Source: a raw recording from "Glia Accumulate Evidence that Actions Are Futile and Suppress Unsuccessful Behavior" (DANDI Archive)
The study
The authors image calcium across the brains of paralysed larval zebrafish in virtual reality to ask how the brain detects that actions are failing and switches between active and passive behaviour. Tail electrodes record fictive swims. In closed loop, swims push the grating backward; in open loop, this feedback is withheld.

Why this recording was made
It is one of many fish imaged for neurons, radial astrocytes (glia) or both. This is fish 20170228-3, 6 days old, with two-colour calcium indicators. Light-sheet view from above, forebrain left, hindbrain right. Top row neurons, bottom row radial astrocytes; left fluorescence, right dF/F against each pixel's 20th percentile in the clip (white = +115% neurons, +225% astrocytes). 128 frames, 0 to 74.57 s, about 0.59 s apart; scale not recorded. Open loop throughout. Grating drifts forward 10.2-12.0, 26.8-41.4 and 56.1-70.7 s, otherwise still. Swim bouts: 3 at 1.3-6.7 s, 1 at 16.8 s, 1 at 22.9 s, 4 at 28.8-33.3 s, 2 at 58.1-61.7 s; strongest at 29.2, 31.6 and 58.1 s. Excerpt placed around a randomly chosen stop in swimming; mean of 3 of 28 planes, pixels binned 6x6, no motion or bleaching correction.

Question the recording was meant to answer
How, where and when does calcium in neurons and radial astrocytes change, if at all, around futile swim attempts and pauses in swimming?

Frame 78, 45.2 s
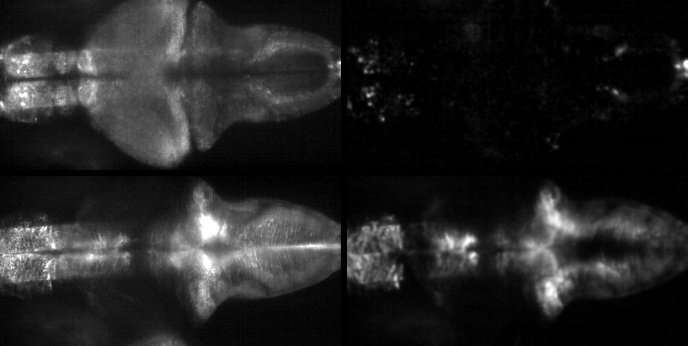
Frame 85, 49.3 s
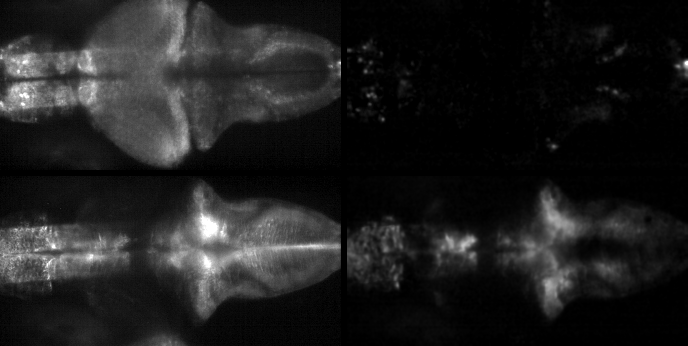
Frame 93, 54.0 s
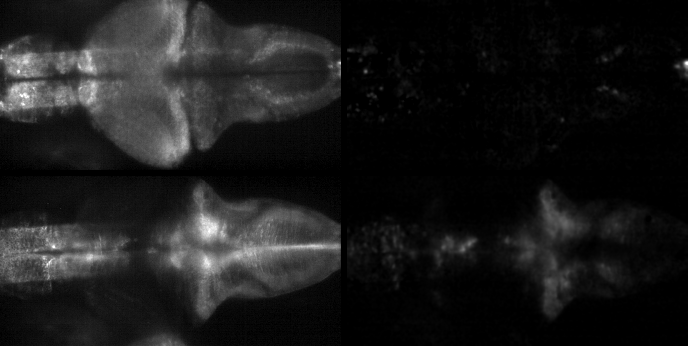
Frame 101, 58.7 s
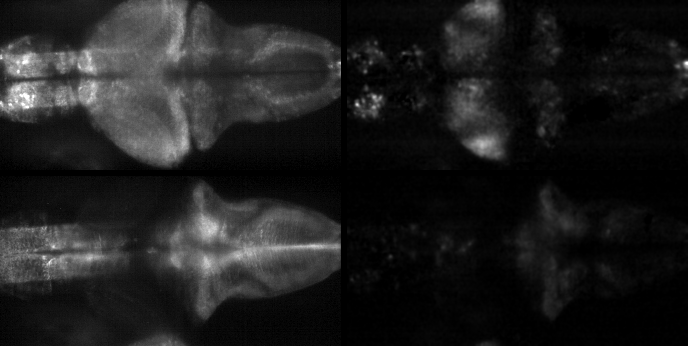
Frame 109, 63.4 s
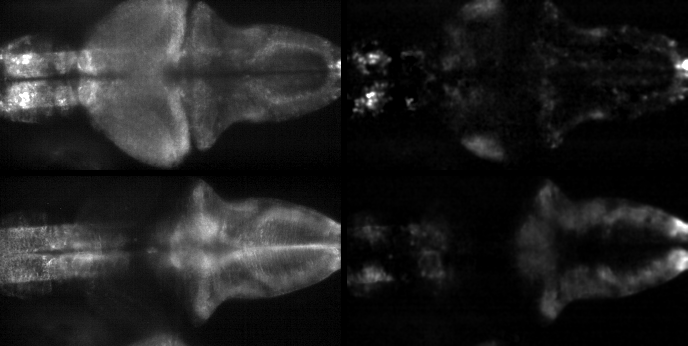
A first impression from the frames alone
The last glial hot spot lies at nearly the same place as the medullary neurons that ramp during passivity. Frames: as the glial response ages, a paired patch beside the mid-hindbrain midline stays brightest while caudal and outer parts clear (44.6-52.8 s, and more sharply at 72.2-74.6 s). By rostrocaudal level and distance from the midline, it nearly matches the paired neuronal clusters that climb under drift and outlast it. The notes treat these as separate. Inference: local neuron-to-glia drive by persistently active cells may shape the late glial pattern, on top of a broad early signal such as noradrenaline. The reverse direction, shared input, an anatomical hot spot or some bleed-through are also possible. The glial patch looks broader than the clusters, which argues against pure bleed-through.

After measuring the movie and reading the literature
Late glial glow sits on slow-ramping medullary neurons
In one zebrafish, in both of two episodes after it stopped swimming, support cells (glia) in the hindbrain stayed active unusually long around two small mirror-image groups of slowly ramping neurons, but a sister fish did not clearly show this and the film cannot say which cell type, if either, drives the other.

When this larva stops swimming in open loop, hindbrain radial astrocytes light up for tens of seconds while two small paired groups of medullary neurons ramp. The first reader noted that the last glial glow lies nearly where those neurons are and suggested local neuron-to-glia drive. The decisive tests, silencing, many trials and plane-by-plane overlap, cannot be run on this clip, and the one other fish that could be measured shows no clear repeat.

In this fish the spatial claim holds in 2 of 2 epochs, with limits. The panels are offset by about 7 px, revealed by faint neuronal bleed-through. Once corrected, late glial peaks lie 2-7 px from the clusters. They are not identical: three of four late peaks are 7 px away, where neurons are nearly silent. And in the first epoch the brightest late glia are further rostral.

Much of the pattern has a simple source. Glial calcium starts laterally and moves toward the midline, so any late picture shows medial glia, and the cluster time course is shared by many glial pixels. Yet after amplitude and peak time are accounted for, glia at both clusters stay brighter than expected. Only 0.1-1.5% of mirror-image site pairs match this in epoch 1 and 2.3-4.4% in epoch 2. Optical leakage does not explain it. But the two residual maps correlate 0.84, so a fixed regional feature of these glia would look the same.

Cause is untested. The short drift at 10-12 s raises the clusters by 10-12% with no glial rise. Beside the upper cluster glia differ threefold between epochs while the cluster peaks similarly. In the sister fish medial glial hot spots are 13-22 px from similar clusters, though those clusters were weak or silent at the time, so this is a weak negative.

The nearest paper I opened favours the opposite direction: astroglia release ATP, adenosine forms, and swim-suppressing L-MO neurons stay active (PMC12265949). It also raises local neuronal tuning of astroglia as a possibility. Drift-integrating SLO-MO neurons are another candidate identity (PMC12889612). The source paper could not be opened.

Averaging three planes could by itself create the overlap in projection; excerpting leaves only two epochs; the 20th-percentile baseline scales amplitudes but is shared by both epochs. My judgement: a real projected co-location in one fish, most likely regional glial properties or shared input, then glia-to-neuron drive. Local neuronal drive remains possible but weakly supported.

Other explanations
1) Glia drive or sustain the neurons (adenosine route, L-MO-like), about 25%. For: the large ramp follows swimming, runs with the glia and outlasts drift; published astroglia -> L-MO route. Against: clusters respond to a short drift without glia; L-MO identity not established. 
2) Active neurons locally boost or prolong glial calcium on top of noradrenaline (first reader), about 15%. For: co-centred paired excess in 2 of 2 epochs; near-zero lag. Against: no glial response to the 10-12% neuronal rise at 10-13 s (a threshold or permissive noradrenaline could excuse it); adjacent upper glia differ 3-fold with similar neurons; raw glial peaks mostly sit 7 px off the clusters, where neurons are nearly silent; sister fish shows no clear excess (weak negative). 
3) Bleed-through as main cause, <5%: at most 0.27 x about 10.6 = 2.9 of 21-26 glial raw units; nothing at the first drift; subtraction leaves the excess. Reverse bleed is excluded because glial peaks have almost no neuronal signal. 
4) Projection: planes 13, 16 and 19 are averaged, so the two could lie at different depths. Unresolved, and sufficient by itself to create apparent overlap. 
5) Clusters are drift integrators (SLO-MO-like) that merely lie there: compatible with the best reading; drift-pulse response and slow decay fit; identity inferred.

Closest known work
Nearest opened: PMC12265949 (passages read). Futility -> NE-MO -> astroglia -> adenosine -> persistent L-MO activity, with neuronal adora2b near L-MO. Same: medullary neurons active with glia during passivity. Differs: direction is glia to neurons, and no co-located late glial hot spot in the passages read. It calls astroglial activation 'widespread and quite synchronized' and suggests that local neuronal activity could modulate astroglial sensitivity to norepinephrine, close to the first reader's idea and offered there as a possibility. Left as new: only the local, late co-location in this one fish. 
PMC12889612 (passages read): L-MO is swim-anticorrelated and astroglia-activated; SLO-MO integrates drift. Same: candidate identities. Differs: no local glial persistence in passages read. 
PMC11089000 (passages read): noradrenaline-gated centripetal calcium in mouse hippocampal astrocytes. Same: inward sweep. Differs: species and cell type, no neuron-centred hot spot. 
PMC13104814 (passages read): NE-MO and astroglia in hypoxia; no local overlap seen. PMC10783638: not open.

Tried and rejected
Treating the panels as registered: rejected, 7 px offset. Static-image registration: unstable, not used. Near-perfect trace correlation as evidence of coupling: rejected, 20-24% of bright glial pixels do as well. Bleed-through as main cause: rejected by amplitude. Inward sweep alone: insufficient in this fish. Lag for direction: rejected; within one 0.59 s frame, with unknown indicator kinetics. Counting the two epochs as independent: rejected, residual maps correlate 0.84. Sister fish as a strong negative: rejected, its clusters were weak or silent and its glia dim in the late windows.

